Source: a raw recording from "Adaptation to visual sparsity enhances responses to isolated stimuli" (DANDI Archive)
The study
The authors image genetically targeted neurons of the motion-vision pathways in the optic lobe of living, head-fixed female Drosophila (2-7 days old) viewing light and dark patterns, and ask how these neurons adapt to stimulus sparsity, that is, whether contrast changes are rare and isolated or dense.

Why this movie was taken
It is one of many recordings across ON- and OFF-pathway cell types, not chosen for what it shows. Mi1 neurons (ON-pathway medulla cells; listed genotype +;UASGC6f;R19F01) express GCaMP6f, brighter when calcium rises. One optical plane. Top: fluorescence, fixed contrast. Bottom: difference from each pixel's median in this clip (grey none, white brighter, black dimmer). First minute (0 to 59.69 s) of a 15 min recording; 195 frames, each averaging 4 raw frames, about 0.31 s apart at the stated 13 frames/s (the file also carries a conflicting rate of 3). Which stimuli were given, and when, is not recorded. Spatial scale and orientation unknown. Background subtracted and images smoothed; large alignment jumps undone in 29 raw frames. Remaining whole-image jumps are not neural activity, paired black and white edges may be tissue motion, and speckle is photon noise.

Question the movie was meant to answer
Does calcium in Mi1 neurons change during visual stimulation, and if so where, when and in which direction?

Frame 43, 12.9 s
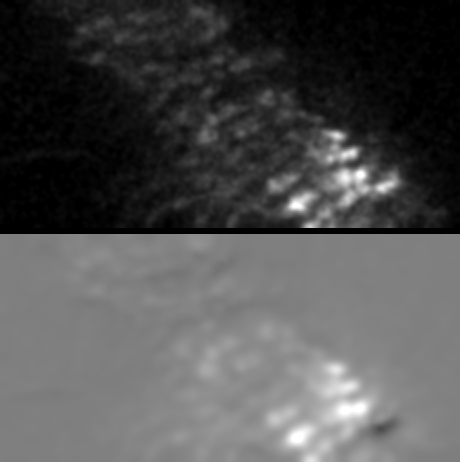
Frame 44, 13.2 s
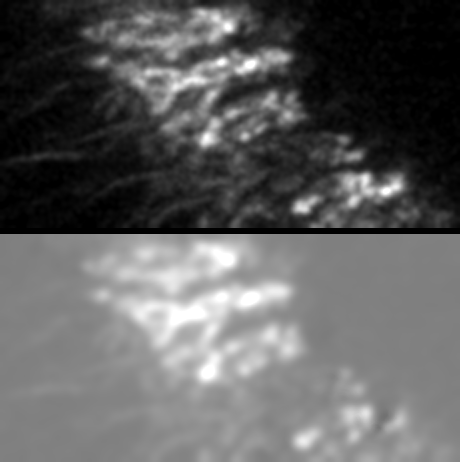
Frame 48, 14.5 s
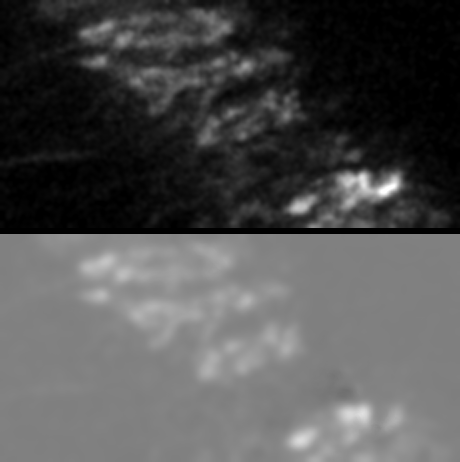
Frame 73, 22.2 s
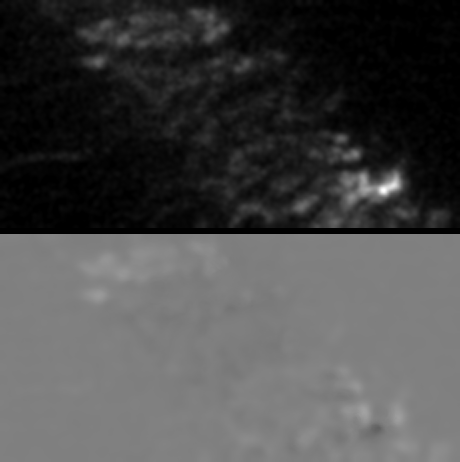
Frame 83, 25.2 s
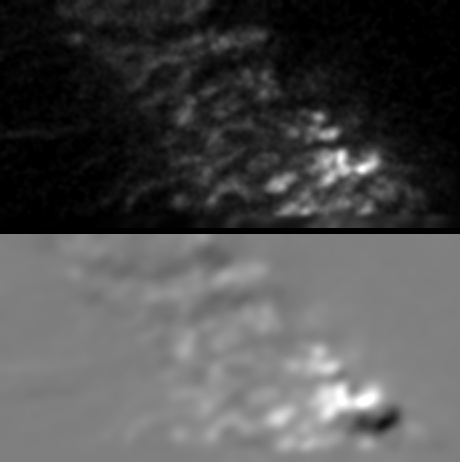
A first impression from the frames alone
Tissue shifts accompany every margin-to-far passage, suggesting a movement reflex tied to one direction. The notes record a tissue, focus or whole-image shift at all four margin-to-far passages: changed texture at 12.9 s, a whole-image jump at 25.2 s, a shift at 37.2 s and smearing at 49.5 to 49.8 s. Far-to-margin passages are less consistent, with little displacement near 8.0 and 44.6 s but some near 20.9 and 32.0 s. If the bias holds, the fly may make a reflex movement to one stimulus direction. From other work, Drosophila can move the retina with small muscles even when the head is fixed. Such a movement could tug the optic lobe and also shift each column's receptive field, altering the calcium pattern. Retinal movement here is speculation, and four events are few.

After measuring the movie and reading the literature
Fly brain image shifts with stimulus, both directions
In a fly watching a repeating visual stimulus, the image of the brain tissue shifts by a few pixels when activity sweeps across it in either direction, not in just one; whether the tissue, a reflex or imperfect image alignment causes this is untested.

The tests that would decide this, displacement in raw unaligned frames over the whole recording and simultaneous imaging of the retina, cannot be run on these files. The best available replication of displacement size is not significant (3 of 9 passages measurable, p=0.12-0.14).

The first reader saw the Mi1 mesh shift at four margin-to-far (M>F) passages of activity and proposed a reflex tied to that direction. I tracked tissue texture with a method that recovers imposed shifts and is not fooled by brightening. The image does move, by a few native pixels, mostly across the mesh. Of the four named events, two (12.9 and 37.2 s) are clear, one (25.2 s) is mostly a single-frame slip along the mesh, and one (49.8 s) lies inside a longer bout in which the tissue deforms.

The proposed bias is absent. Five far-to-margin (F>M) passages show 3.2-6.6 px against 1.8-10.9 px at four M>F passages (p=0.80), which meets the reader's refuting condition for this minute. A blur-like drop in image match is stronger at M>F, but fragile.

What remains is narrower. In this movie 8 of 9 passages of either order exceed the quiet upper quartile of across-mesh displacement in a narrow window (p=0.029), 7 of 9 in a middle one (p=0.057), 3 of 9 in the widest (p=0.10). Similar jumps occur with no passage. In a second Mi1 fly with passages at the same times, slip-free displacement correlates with this fly's (r=0.35-0.45, p=0.013-0.006, 80 frames), whichever passage is dropped. But calcium sweeps are shared too; regressing them out weakens the correlation to 0.08-0.31, and none is seen away from passages.

Could processing have produced it? In part, yes. The authors' alignment leaves slips, their algorithm is unknown, four raw frames are averaged into each, and only one minute is shown. Simulated cross-correlation errors are smaller than the movement and do not reverse sign with order, yet resemble its trace. I put stimulus-locked tissue movement at about even odds.

The most novel reading, that shift sign follows sweep order, holds for F>M in 4 of 5 and M>F in 2 of 4 passages here, and is not significant unless one event is dropped. The second fly gives 5 of 5 and 3 of 4, largely with slip frames included. Head-fixed flies do move their retinas to track motion (PMC10103069), but nothing here shows that this moves the medulla.

Seen: displacement, slips, no one-direction bias. Untested: cause, mechanism, stimulus direction. The source paper could not be read; its abstract does not report this.

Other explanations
A. Reflex to one direction only (first reader's): 5 of 5 F>M passages also show 3.2-6.6 px (widest window), p=0.80 for a difference; one of its four events is largely an alignment slip, another part of a bout. About 5-8%; the blur dip at M>F is the only support.
B. Direction-signed, optokinetic-like movement (retinal muscles or other): sign partly follows passage order (see novel case); no retina imaged. About 20%.
C. Authors' alignment biased by where calcium is bright. Simulated on motion-free data, plain cross-correlation gives across-mesh s.d. 0.32-0.9 px against 1.78 observed and no sign reversal; but its predicted trace correlates with the observed (r 0.21-0.73), phase correlation gives s.d. 3.2 px without the pattern, and the authors' algorithm is unknown. Weaker correlation after regressing out activity also points here. Sole cause of the passage-linked part, about 30%.
D. Spontaneous movement (proboscis, legs): explains 34.2 s and the 48-53 s bout; coincidence with passages by chance about 20%; makes the between-fly correlation unexpected.
E. Startle or arousal at any stimulus change: fits both orders, predicts no sign. About 20%.
F. Photoreceptor photomechanical twitches: retinal; nothing found to suggest they move the medulla. Under 5%.
B and E together make up most of the 50% for stimulus-locked tissue movement.

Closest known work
Nearest: PMC10103069 (opened). Drosophila with heads fixed move the retina with two muscles, smoothly tracking motion in either direction, and receptive fields shift with it. Same: a direction-signed reflex under head fixation. Differs: retina tracked by pseudopupil and electrical recording; the passages I read do not report medulla displacement in calcium imaging. It says the house-fly muscle attaches to the orbital ridge, cuticle around the retina and part of the optic lobes; this makes a tug plausible and does not test it. What would be left as new is a stimulus-locked medulla shift, which is not established here.
PMC8944591 (opened, keyword passages): photomechanical photoreceptor twitches; local light did not trigger intraocular muscle contraction in head-fixed flies. Differs: photoreceptors, not medulla.
PMC12214772 (abstract only): brain motion confounds two-photon signals in freely moving animals. Differs: no stimulus-locked displacement in the abstract.
PMC4126468 (abstract only): review of fly retinal micro-movements.

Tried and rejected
Registration limited to 8 px clipped frame 83; repeated with 18 px. Mean peak-to-peak p=0.00 as printed rejected as driven by 49.8 s; medians used instead, and significance then depends on the window. Largest single step was not significant at passages (p=0.07-0.18). Signed contrast was not significant in the first window; the second was chosen after seeing the traces. First registration of rec_16123685 fell into two positions; redone with slip frames masked. Tested whether slips are passage-locked: they are not. Third Mi1 and Tm3 movies lack a clean alternating passage sequence; L5 movie has a sweep sequence but registers too poorly (match below 0.7 in 186 of 195 frames). p values are uncorrected across several windows and statistics.

